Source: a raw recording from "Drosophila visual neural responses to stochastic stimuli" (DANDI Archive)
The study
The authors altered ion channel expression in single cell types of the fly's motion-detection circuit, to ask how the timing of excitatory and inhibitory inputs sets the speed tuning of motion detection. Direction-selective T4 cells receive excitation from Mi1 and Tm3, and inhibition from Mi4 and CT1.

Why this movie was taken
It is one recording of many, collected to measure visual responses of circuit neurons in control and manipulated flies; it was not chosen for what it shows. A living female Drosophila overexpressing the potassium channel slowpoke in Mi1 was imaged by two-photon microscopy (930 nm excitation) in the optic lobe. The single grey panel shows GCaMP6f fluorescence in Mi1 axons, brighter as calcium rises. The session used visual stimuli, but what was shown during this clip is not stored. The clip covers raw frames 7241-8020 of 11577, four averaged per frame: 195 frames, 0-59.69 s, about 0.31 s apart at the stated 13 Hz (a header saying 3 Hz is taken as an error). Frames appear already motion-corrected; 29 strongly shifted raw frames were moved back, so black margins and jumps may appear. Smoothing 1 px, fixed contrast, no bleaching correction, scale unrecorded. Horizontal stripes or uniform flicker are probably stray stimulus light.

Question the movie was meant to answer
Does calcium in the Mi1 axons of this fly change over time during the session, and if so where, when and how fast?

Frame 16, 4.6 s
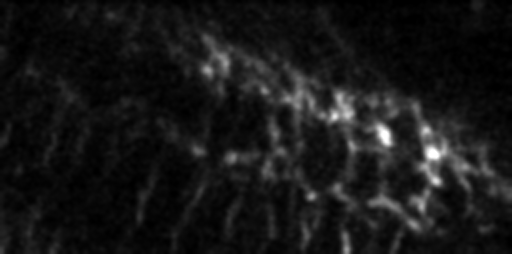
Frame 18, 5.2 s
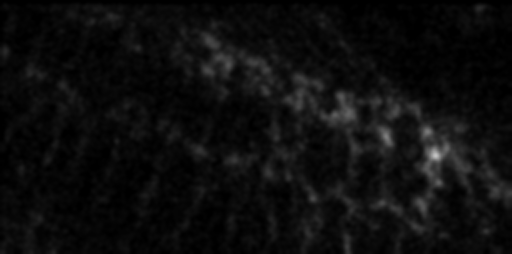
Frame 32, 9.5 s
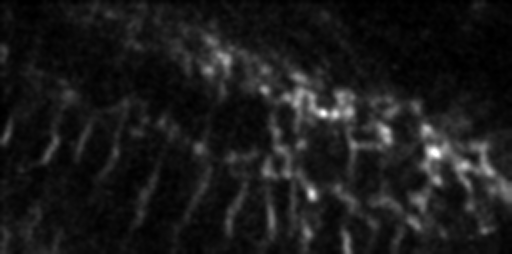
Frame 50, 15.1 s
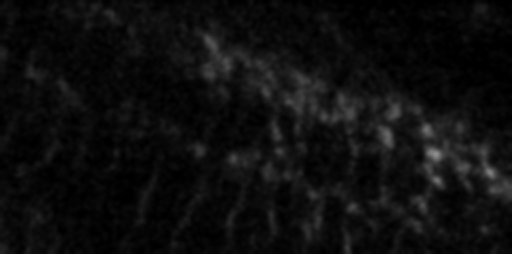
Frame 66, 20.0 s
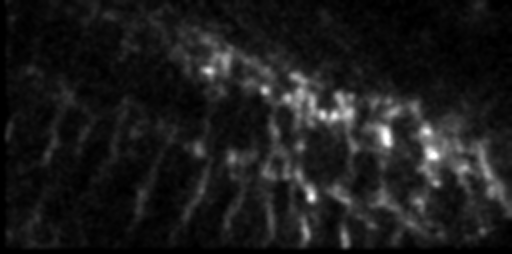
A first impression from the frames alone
The large bouton's late fall varies several-fold between cycles. This column falls last, but the notes give a lag of only 0.2-0.3 s in four falls and 0.8-0.9 s near 24.6 and 35 s. At 24.6 s the chain has lost almost half its signal while the large bouton and its neighbours remain bright, and at 35.7 s it is the brightest structure left. A fixed property such as bouton size, pump density or indicator level should give a similar delay each time. Variation between cycles favours local light ending at different times, or activity-dependent clearance. Clipping of the core cannot explain it, because the flanks and unclipped neighbours lag too.

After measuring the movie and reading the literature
One column's late dimming is ordinary timing variation
In this fly's Mi1 nerve endings one bright column dims after a neighbouring group in all 5 usable cycles, by about 0.1-0.3 s in three, 0.5 s in one and 0.8 s in one, a spread that ordinary local response fluctuations plus a fixed delay can account for; the cause, probably the unrecorded visual stimulus, is untested.

Mi1 neurons carry light-increase signals, column by column, to the fly's motion detectors. In this fly, with extra slowpoke channel in Mi1, axonal calcium alternates about 5 s high and 5 s low. The first reader saw that a large bouton, with the boutons above and below it, dims later than a central chain, by an amount that varies between cycles.

What could not be tested comes first: the stimulus is not stored, so no lag can be tied to light ending at that point in visual space. The cause below is inferred.

The lag is real. It is positive in 5 of 5 usable falls for 3 of 3 boutons, and for the large bouton is 0.21, 0.12, 0.85, 0.48 and 0.28 s; it survives removal of clipped pixels. Frames are 0.31 s apart, so only fall 3, at 24.6 s, stands well clear of the rest; frames 81-83 show it by eye. Fall 4 is nearer 0.5 s than 0.8-0.9 s, and fall 6 is spoiled by a 19-23 px shift.

How unusual is the spread? A fixed kernel applied to the chain predicts 0.21-0.50 s and already makes fall 3 the longest. The observed range exceeds that kernel plus OFF-phase noise in two of three boutons (p = 0.007, 0.009; the third 0.075). It does not exceed the kernel plus the column's ordinary departures from the chain (p = 0.12-0.26). So the falls show nothing beyond the local differences present throughout the recording.

Those differences most likely reflect local visual drive. Fall order changes across the field between cycles here and in a second slowpoke fly. In a NaChBac fly, 3 of 5 pulses sweep across the tissue, two one way and one the other. Against this, rise and fall order match only weakly (3 of 4 cycles positive, one negative), and three other movies gave only a coarse left-right test without clear reversals, the control showing zero delay in 6 of 6 windows. A fixed slower column remains a serious rival.

Activity-dependent clearance fits less well. The extremes of level and lag agree, but falls 1 and 5 start above fall 4 and lag less, and the large bouton's decay, once begun, is fastest in fall 3.

The source paper could not be opened. In the nearest paper opened, PMC13211874, Mi1 terminals hold a plateau in light, return to baseline at offset and have local receptive fields. Columns with local fields dimming at different moments are then expected. This is a minor case of ordinary retinotopic timing, and a caution against reading bouton lag as calcium clearance without the stimulus.

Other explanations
1. Fixed slower kinetics of the column, with falls of different shape plus noise, as the main cause (about 22%). For: positive lag in 5 of 5 falls for 3 of 3 boutons; the fixed kernel ranks fall 3 longest. Against: it gives 0.21-0.50 s for 0.13-0.84 s observed, beyond OFF-phase noise in 2 of 3 boutons; cross-validated remainder positive in falls 3 and 4 only, of five.
2. Activity-dependent clearance or indicator saturation (about 7%). For: highest pre-fall level (1.24, fall 3) has the longest lag, lowest (0.79, fall 2) the shortest; n = 5. Against: falls 1 and 5 (1.08, 1.09) start above fall 4 (1.03) but lag less; decay in fall 3 is the fastest of the five for the large bouton, though not for the other two; tails pause or rise slightly (lower bouton 0.22 to 0.31 in fall 1), within reach of noise.
3. Motion or focus (about 4% in falls 1-5; likely contributes to fall 6).
4. Clipping or display processing (about 2%): lag persists in unclipped pixels.
Raw-data handling: averaging 4 raw frames limits timing to about 0.31 s, so the differences among 0.12-0.28 s are not interpretable and fall 4's margin is one frame; fall 3 lags by about 2.5 frames, so averaging alone cannot produce it. One-pixel smoothing and out-of-focus light mix neighbours, which would reduce local lags. Moved frames affect fall 6. The excerpt supplies only 5 usable falls and hides whether identical stimuli repeat.

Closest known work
Nearest opened: PMC13211874: GCaMP6f two-photon recording of Mi1 axon terminals; a plateau to light, return to baseline at light offset, local receptive fields with a fast ON and slow OFF part mapped with 5-degree noise bars; silencing C2 delays the filter. Same: cell type, compartment, indicator, offset fall. Differs: no slowpoke, averages across cells, no offset lag per bouton or per cycle in the passages read. What is left as new is only the descriptive note of unequal lags in one column.
PMC12672718 (opened): model with replotted Mi1 receptive fields and step responses; no boutons.
PMC6079023 (opened): Mi1 excited by light increments; indicator affinity changes response delay; ex vivo, other indicators.
PMC4948842 (abstract only): mitochondria-dependent clearance differs between mouse boutons; precedent for fixed differences, not for variation between cycles.

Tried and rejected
Corrected from my first version: map correlations of -0.94 to 0.97 in rec_15982918 came from a peak-based measure on 157 blocks; traces and strips show 3 of 5 clear sweeps, so the claim is narrowed. "A fixed filter cannot explain the spread" was too strong: it fails against OFF-phase noise but not against the column's own ordinary fluctuation. Rise delays up to 0.89 s come partly from slow, stepped rises and are not used as support. Dark-corner stray light as a stimulus clock: r = 0.50 and 0.58, no clean marker. Exponential fits: output cut off, not used. Fall 6: dropped.

